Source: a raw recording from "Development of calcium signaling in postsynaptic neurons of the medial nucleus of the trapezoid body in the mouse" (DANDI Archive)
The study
The authors image calcium in neurons of the medial nucleus of the trapezoid body (MNTB), an auditory brainstem relay driven by the calyx of Held, in slices from mice aged one day to three weeks. They apply receptor agonists or electrical stimuli and ask how calcium signalling through these receptors changes with age around hearing onset (about day 12).

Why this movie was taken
It is one of many recordings across ages and agonists; here NMDA, agonist of NMDA-type glutamate receptors, is applied to a slice from a female listed as postnatal day 14 (age unsure: birth date 8 July, session label "8aug"). Widefield GCaMP fluorescence, brighter when calcium rises. Left: fluorescence, fixed contrast, not bleach-corrected. Right: dF/F against the first 40 s, smoothed and roughly corrected for bleaching using the last 40 s; dark grey is no change, black -8.2%, white +24.7%. Motion is uncorrected: paired light and dark edges suggest movement, slowly darkening cells may be bleaching, bands or uniform shifts may be optical. 100 frames, about 6 s apart (every second raw frame, 4x4 binned), 0 to 594.9 s. Drug time and dose are not stored; scale not recorded; orientation may be changed.

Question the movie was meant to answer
Does calcium in MNTB neurons change when NMDA is applied at this age, and if so, when and in which cells?

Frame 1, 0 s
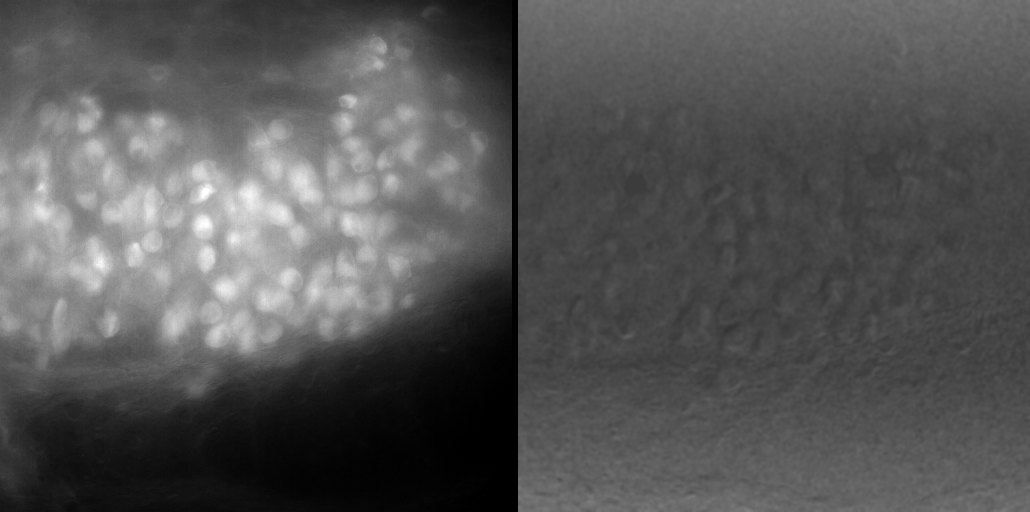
The MNTB's principal neurons fill this slice as a dense band of rounded, GCaMP-bright cell bodies, bordered by dim tissue that is probably fibre tracts and neuropil with little indicator. In the intact brainstem, each neuron is typically driven by one giant terminal, the calyx of Held. Its glutamate opens fast AMPA receptors that trigger precisely timed spikes, and the neuron turns them into glycinergic inhibition for other auditory nuclei. NMDA receptors add a slower, calcium-permeable current, but magnesium blocks them near rest. Bath NMDA must therefore partly overcome that block. If it depolarizes the cells, calcium could enter through the receptors themselves and through voltage-gated channels. In other work, NMDA currents at this synapse shrink around hearing onset, so at about P14 (age uncertain) the response could be weak or uneven.

At present the neurons appear to be at resting calcium: dF/F is nearly flat across the nucleus, and no soma stands out as active. The faint relief around cell edges fits slight movement, and the lighter zones outside the nucleus are probably optical. Resting brightness differs between cells, but this reflects indicator level and depth as well as calcium, so it does not predict which will respond.

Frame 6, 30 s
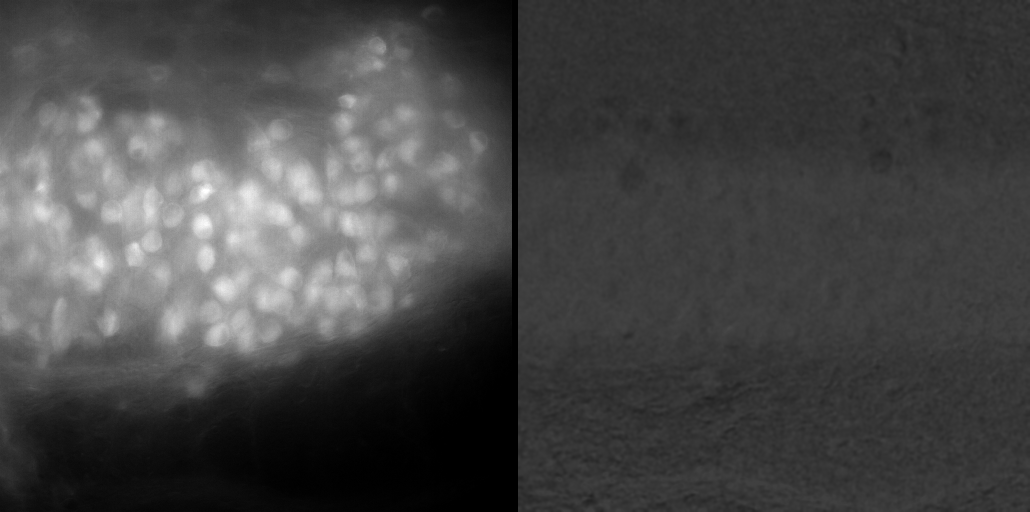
The nucleus as a whole remains at resting calcium, with no population rise that would suggest NMDA has reached the receptors or opened them. Most somata keep their fluorescence, and the edge relief has faded, so the slice sits closer to its baseline position. The straight-edged bands cross cells and surrounding tissue alike, so they are probably optical.

Two neurons are exceptions. One inside one end of the band brightens by about 3% between 0 and 6 s, holds to 18 s and is back down by 30 s. The other, close to the band's outer border toward the opposite end, rises about 3% at 12–18 s and drops back by 24 s. The changes fill whole somata while the neighbours stay level, which slice movement or a focus change would not do. They are probably brief spontaneous calcium entry followed by clearance, perhaps from bursts of firing or leftover synaptic input. The dip below baseline afterwards means that calcium was higher moments earlier, not that the neuron is inhibited. Any NMDA response must exceed this background.

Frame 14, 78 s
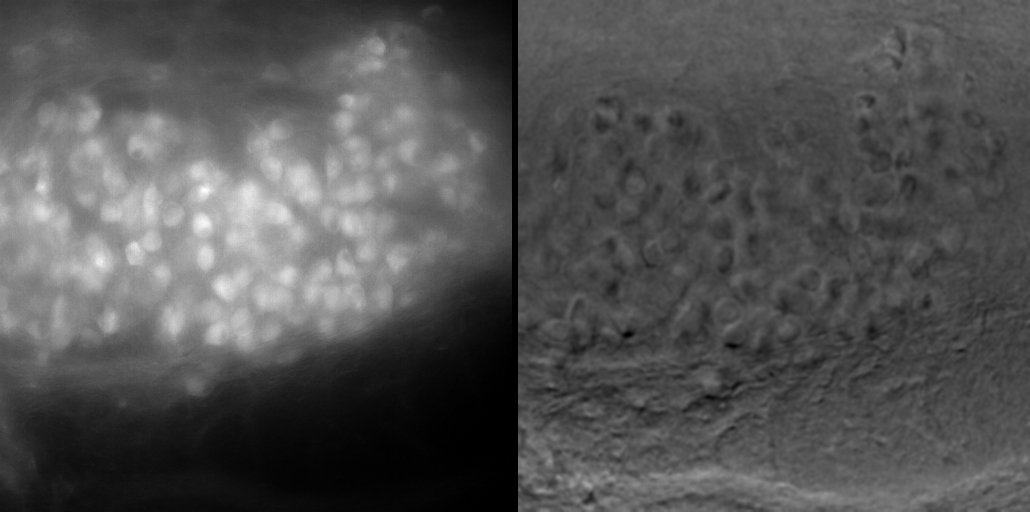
The MNTB neurons still show no population calcium response. If NMDA has reached the slice, it has not yet raised calcium across the nucleus. One neuron is nonetheless active: the cell inside one end of the band that brightened at 6 s does so again at about 42 and 72 s, each time as a whole soma and by 2–3% against its surroundings, sinking back in between. Repeats about 30 s apart beside level neighbours fit recurrent spontaneous calcium entry, perhaps from bursts of firing.

From about 48 s the slice shifts and drifts in focus: paired light and dark edges build steadily around somata and along the bordering fibres, while cell outlines soften. A solution change could have moved the slice, and cell swelling could contribute, but neither can be established here. The tissue outside the nucleus lightens in a single step at 48 s, even where there are few labelled cells, so this is probably optical rather than neuropil activity.

Several neurons along the border opposite the fibres grow dimmer. Because this deepens along with the edges, defocus or bleaching is likelier than falling calcium.

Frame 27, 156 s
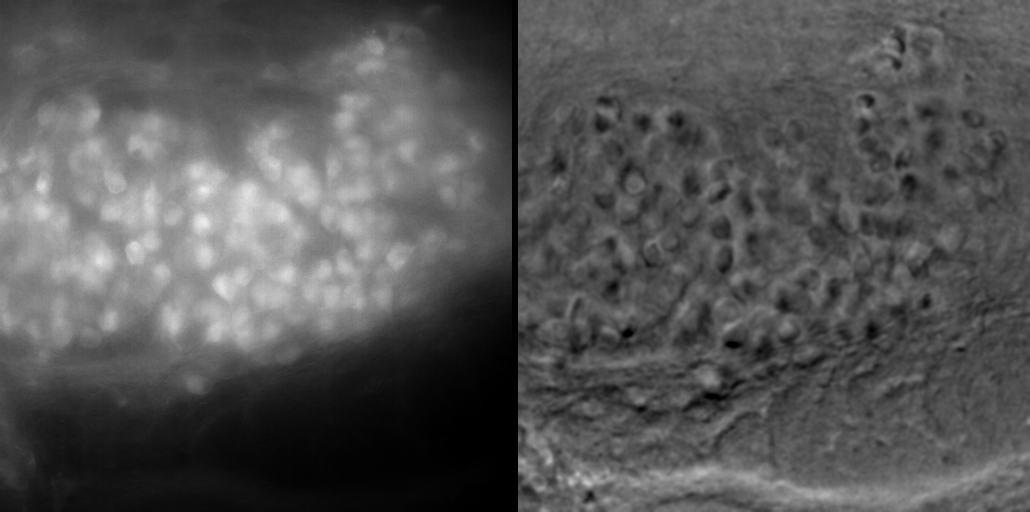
The MNTB neurons still show no calcium response across the population, so through 156 s there is no sign that NMDA has driven calcium entry in the nucleus as a whole. The neuron inside one end of the band keeps its own rhythm, brightening again by 2–3% around 102 and 138 s and sinking between, so its spontaneous calcium entry recurs roughly every 30–36 s. Its rim also sharpens, which movement into focus probably explains, but its repeated filling and fading does not fit a steady focus change.

The other changes present at 78 s deepen gradually in the same places: many somata fall further below baseline while the gaps between them lighten, and the fibre border gains stronger paired edges. Light spreading from somata into their surroundings is what defocus would produce. The slow, one-way course suggests continuing slice drift, perhaps with tissue swelling, plus some bleaching. A modest fall in resting calcium cannot be excluded, but neither can a small response hidden beneath the drift. The dimming at 90 s lasts one frame and is strongest outside the nucleus, including nearly unlabelled tissue, so it is probably optical.

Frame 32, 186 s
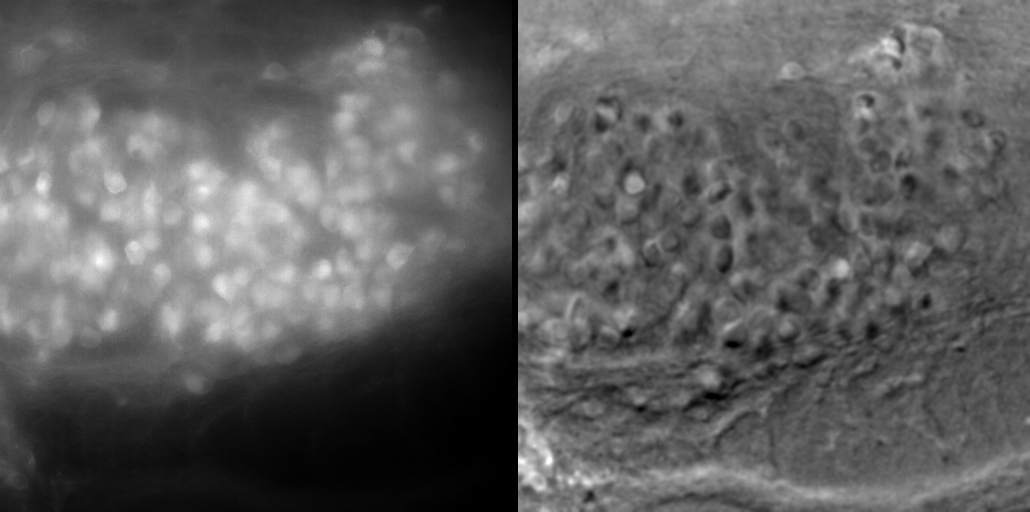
A calcium response now starts in the MNTB and in tissue around it, the first rise shared by many cells. A soma just outside the band, on the side away from the fibres, begins to emerge at 168 s and is clear by 174 s. A neuron nearer the fibre border starts at 168 s and is bright by 180 s. The neuron at the near end that had been brightening every half minute or so now rises again and keeps filling to 186 s, far beyond its earlier rises, as if a stronger drive were added to its spontaneous one. These whole somata brighten while the neighbouring edge patterns barely change, so calcium entry is likelier than movement.

Between 174 and 186 s about two in five of the somata that can be followed gain more than 2%, mainly at the near end and in the outer tip of the far end. Tissue on the outer side also lightens from 168 to 174 s while the fibre region does not, perhaps from calcium in neuropil or unfocused cells. This gradual, staggered onset fits NMDA washing in, with cells differing in access, receptor number or depolarization. Many somata in the middle of the band have not yet changed.

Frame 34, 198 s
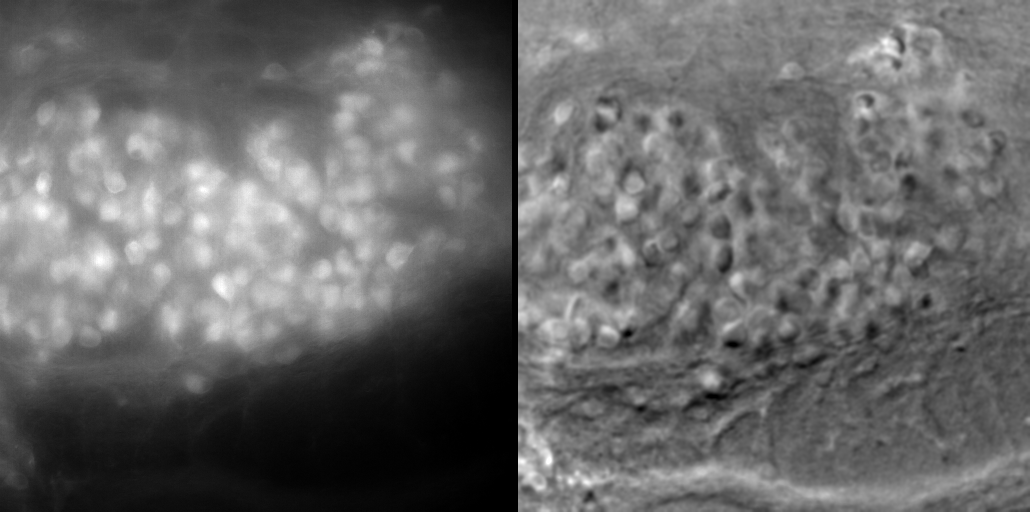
The calcium response is spreading through the MNTB: between 186 and 198 s about five in six somata brighten by more than 2%, the typical cell by 3–4%, and raw fluorescence rises too. The rise is strongest at the near end, where the soma beside the first inner responder fills steadily and overtakes it. A cell at the outer corner of the band, several near the fibre border and one just beyond it also brighten, while the middle of the band is only beginning. Old movement edges barely change, so calcium entry is the better explanation.

This recruitment strengthens the case for NMDA washing in, probably opening NMDA receptors and, through depolarization, voltage-gated calcium channels. The first inner neuron and the early one near the fibre border lose part of their initial peak between 186 and 192 s, so each began with a short surge that was then partly cleared by pumps and exchangers; channel inactivation or reduced firing could contribute. Several somata in mid-band still look dark beside their neighbours, either reached late or masked by drift.

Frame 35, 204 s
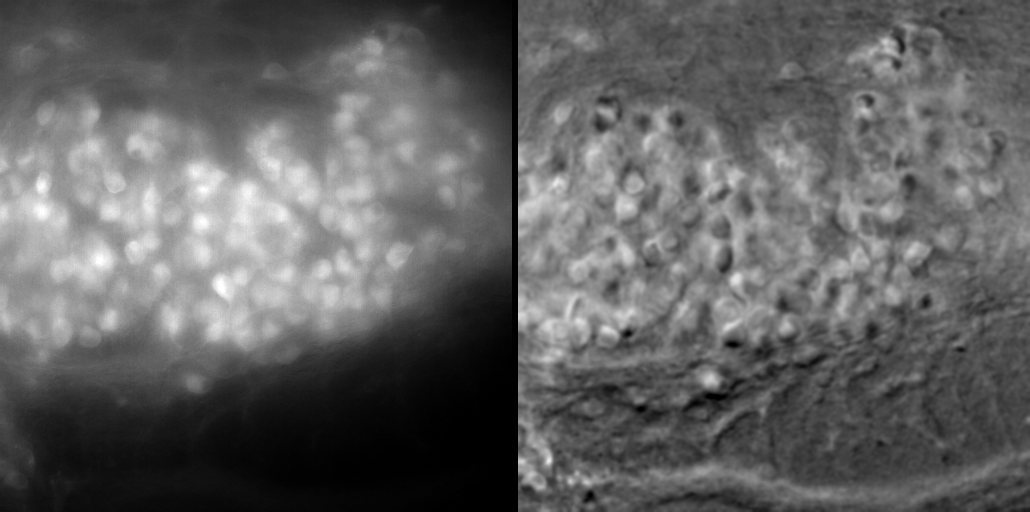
The calcium response now reaches deeper into the MNTB: neurons in the centre of the band gain about 2–3% in these 6 s, as do the cluster in the lobe facing the outer tissue and several somata toward the far end, and raw fluorescence rises with them. The tissue outside the nucleus darkens at the same time, so a whole-field optical shift cannot explain the rise.

Recruitment from the near end and the outer border toward the centre and the fibre border fits NMDA arriving progressively, though differences in receptor number or depolarization could also stagger it. The soma outside the band loses some of its lead over its surroundings, probably as clearance overtakes entry; the dimmer outer-corner cell mostly reflects the optical darkening there. The first inner responders hold most of their calcium and the second still gains slightly, so entry there at least matches clearance. Several mid-band somata look dark amid brightening neighbours, but they too are rising from their earlier level. They lag rather than fail to respond.

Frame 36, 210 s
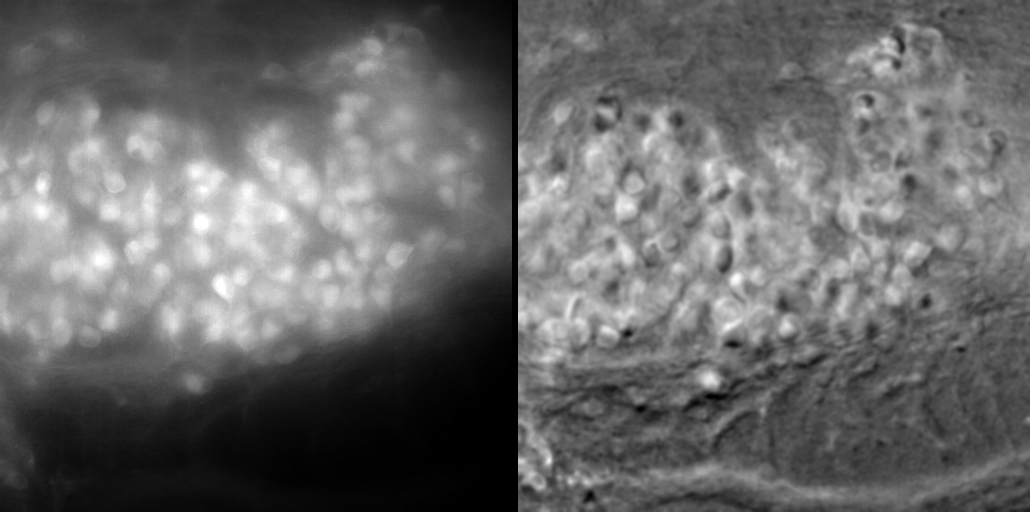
The calcium response is filling in the middle of the MNTB, including cells that had lagged. One mid-band soma that was only slightly above baseline at 204 s, darker than its neighbours, lightens through most of its body by about 5–6%, leaving a dark crescent on one side, and its raw fluorescence also rises. The dark cell next to it lightens more weakly, as does the cluster between the mid-band and the far end. Calcium entry explains this better than movement, because the strong paired edges near the fibre border hardly change. The delay of these cells could reflect slower drug access at their depth, or more time needed to depolarize and relieve magnesium block.

The climb is still general: the typical soma gains about 2% in these 6 s, nearly half gain more than that, and none clearly falls. Entry therefore still exceeds clearance across most of the nucleus. Only the soma outside the band keeps slipping back toward its surroundings. Some cells at the far end remain dark relative to their neighbours, and part of any rise in them could be light scattered from those neighbours.

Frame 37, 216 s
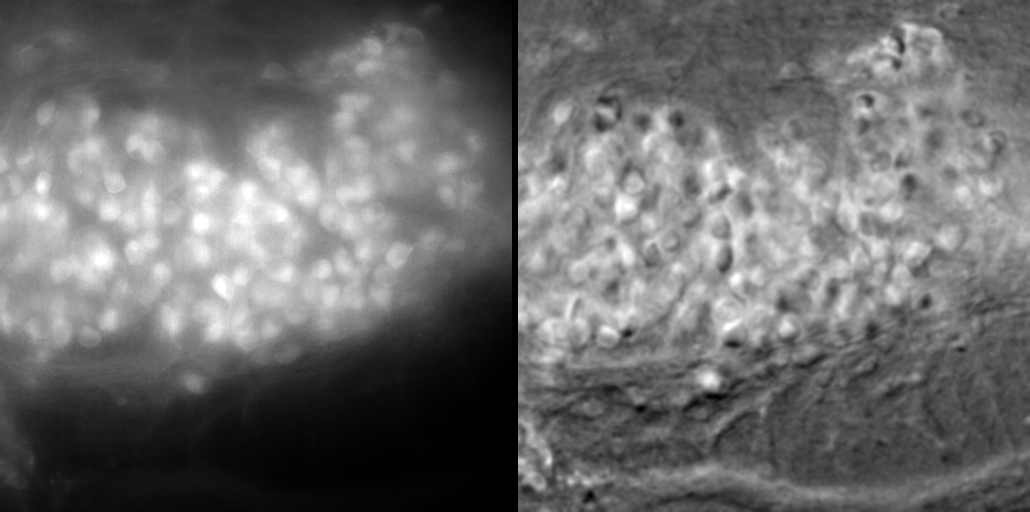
The MNTB's calcium response is still growing, though more slowly: the typical soma gains about 1.4% in these 6 s, against 2% in the previous step, and about a third gain more than 2%. Calcium entry therefore still exceeds extrusion and uptake into stores in most cells, as would be expected if NMDA is present. The gain is now largest in the middle and far parts of the nucleus, in keeping with their later start. The mid-band cell that filled late keeps its calcium and adds a little, and the second inner responder at the near end also still climbs.

The tissue between somata at the far end lightens too. That could be calcium in dendrites or in cells below focus, because the almost unlabelled fibre region is level over the same step.

Several compact dark somata toward the far end stay darker than their neighbours, but at least one has climbed from well below its starting level to slightly above it. How much is its own calcium and how much is light scattered from bright neighbours cannot be separated.

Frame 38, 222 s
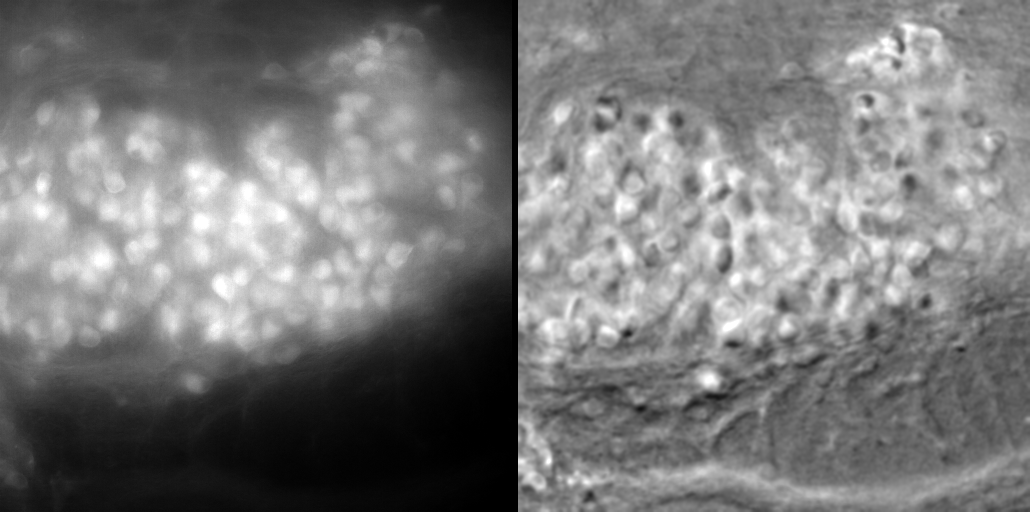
The MNTB's calcium response is still rising overall: the typical soma gains another 1.5%, and about a third gain more than 2%, mostly in the middle and far parts of the nucleus. One neuron at the far outer edge brightens most clearly, by about 6% inside its dark rim; slight movement could contribute there. Tissue outside the nucleus lightens in an optical step at the same time, which adds to the gain at the outer tip, but earlier steps of this kind hardly touched the centre of the band. The gain there is therefore real calcium entry.

The near end, which started first, is close to its maximum, and its second inner responder has begun to fall. Clearance is thus catching up with entry in the earliest cells while it still lags in the later ones, consistent with the staggered start.

The compact dark somata at the far end keep their outlines but lie at or above their own baseline, so they look dark mainly because they stand among brighter cells and carry accumulated drift or bleaching. They cannot be called unresponsive.

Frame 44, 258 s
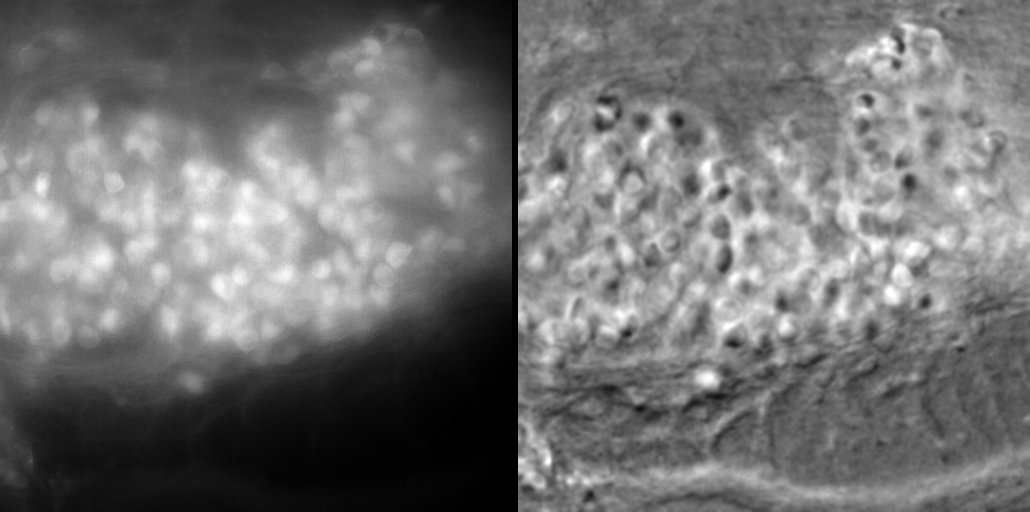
The MNTB's calcium response peaks by about 228 s and then recedes across most of the nucleus; the typical soma loses nearly 5% of its fluorescence by 258 s. A few neurons near the fibre border at the far end peak late. Two adjacent somata there, already climbing with the population since about 200 s, continue upward to 246–252 s and stay bright at 258 s. Their calcium entry outlasts that of their neighbours; slower NMDA access, a longer depolarization or slower clearance could explain it.

Elsewhere, responders in the near and middle parts fade gradually, and the outer-corner cell loses its bright interior. Clearance now probably exceeds entry. NMDA washout, receptor desensitization or calcium-channel inactivation could each reduce entry, and the unknown drug timing leaves these unresolved. Bleaching and continuing defocus probably add to the fall, but cannot explain why neighbours diverge.

Dark somata stand out more as the signal around them wanes, so their deepening is not evidence of inhibition. The neuron just beyond the fibres stays high, so recovery is not uniform.

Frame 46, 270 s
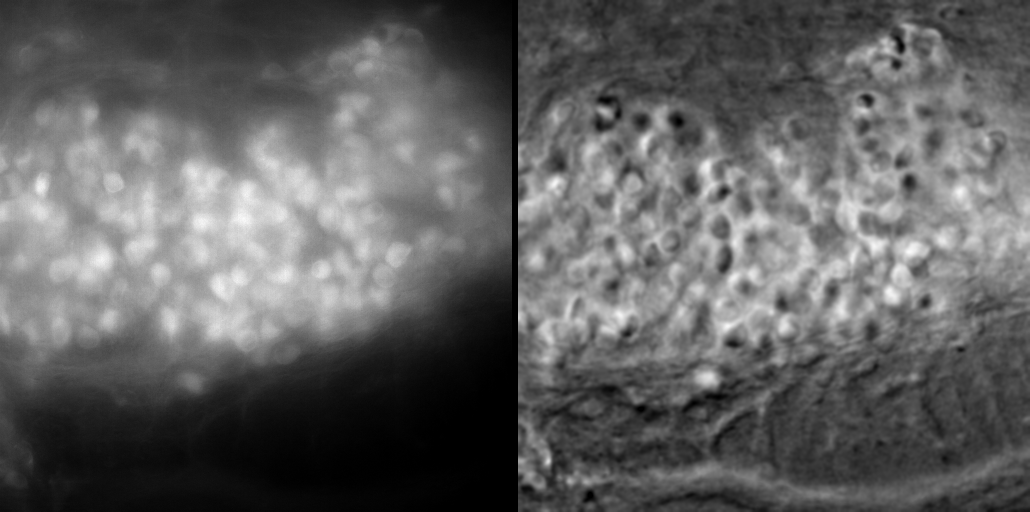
The MNTB neurons keep losing calcium signal: over these 12 s the typical soma dims by about 3%, and nearly all lose at least 2%. The late responders near the fibre border at the far end and the neuron just beyond the fibres still stand out as whole somata, but they have started to fall too. No further soma clearly fills. Clearance therefore probably exceeds entry in almost every cell, including those that held longest, with slow GCaMP decay, bleaching and defocus blurring the true rate.

The tissue outside the nucleus also dims in a step, including the nearly unlabelled fibre region, and this part is probably optical. Earlier steps of that kind changed the centre of the nucleus by less than 0.5%, so they cannot account for the loss within the band. Whether entry is falling because NMDA is leaving, receptors are desensitizing or calcium channels are inactivating is not shown. The dark somata keep their outlines.

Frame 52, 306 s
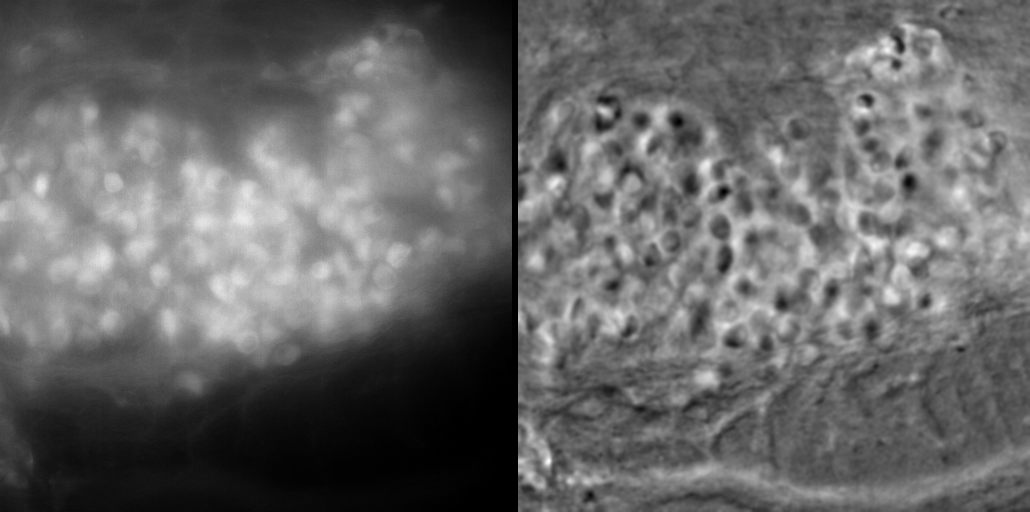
The MNTB's calcium response keeps declining, with one more late responder against the trend. Between 270 and 306 s most active somata drift back toward baseline, including a bright cell near the fibre border, and the typical soma loses another 4%. The neuron just beyond the fibres and the late pair at the far end also fade, though they stay above baseline. The tissue outside the nucleus lightens over the same interval, mostly by 276 s, reversing its earlier dip, so lost background light cannot explain this decline. Extrusion and store uptake probably exceed entry even in the cells that held longest. Falling NMDA, receptor desensitization or calcium-channel inactivation could reduce entry, and bleaching and defocus probably add to the fading.

One soma at the fibre-side edge of the mid-band brightens abruptly at 288 s, in raw fluorescence too, peaks at about 294 s some 5–6% above its surroundings, and is already fading at 306 s. Its neighbours' outlines barely shift, so late calcium entry is likelier than movement. Whether this is delayed NMDA recruitment or spontaneous activity is unclear. The compact dark somata show no new rise.

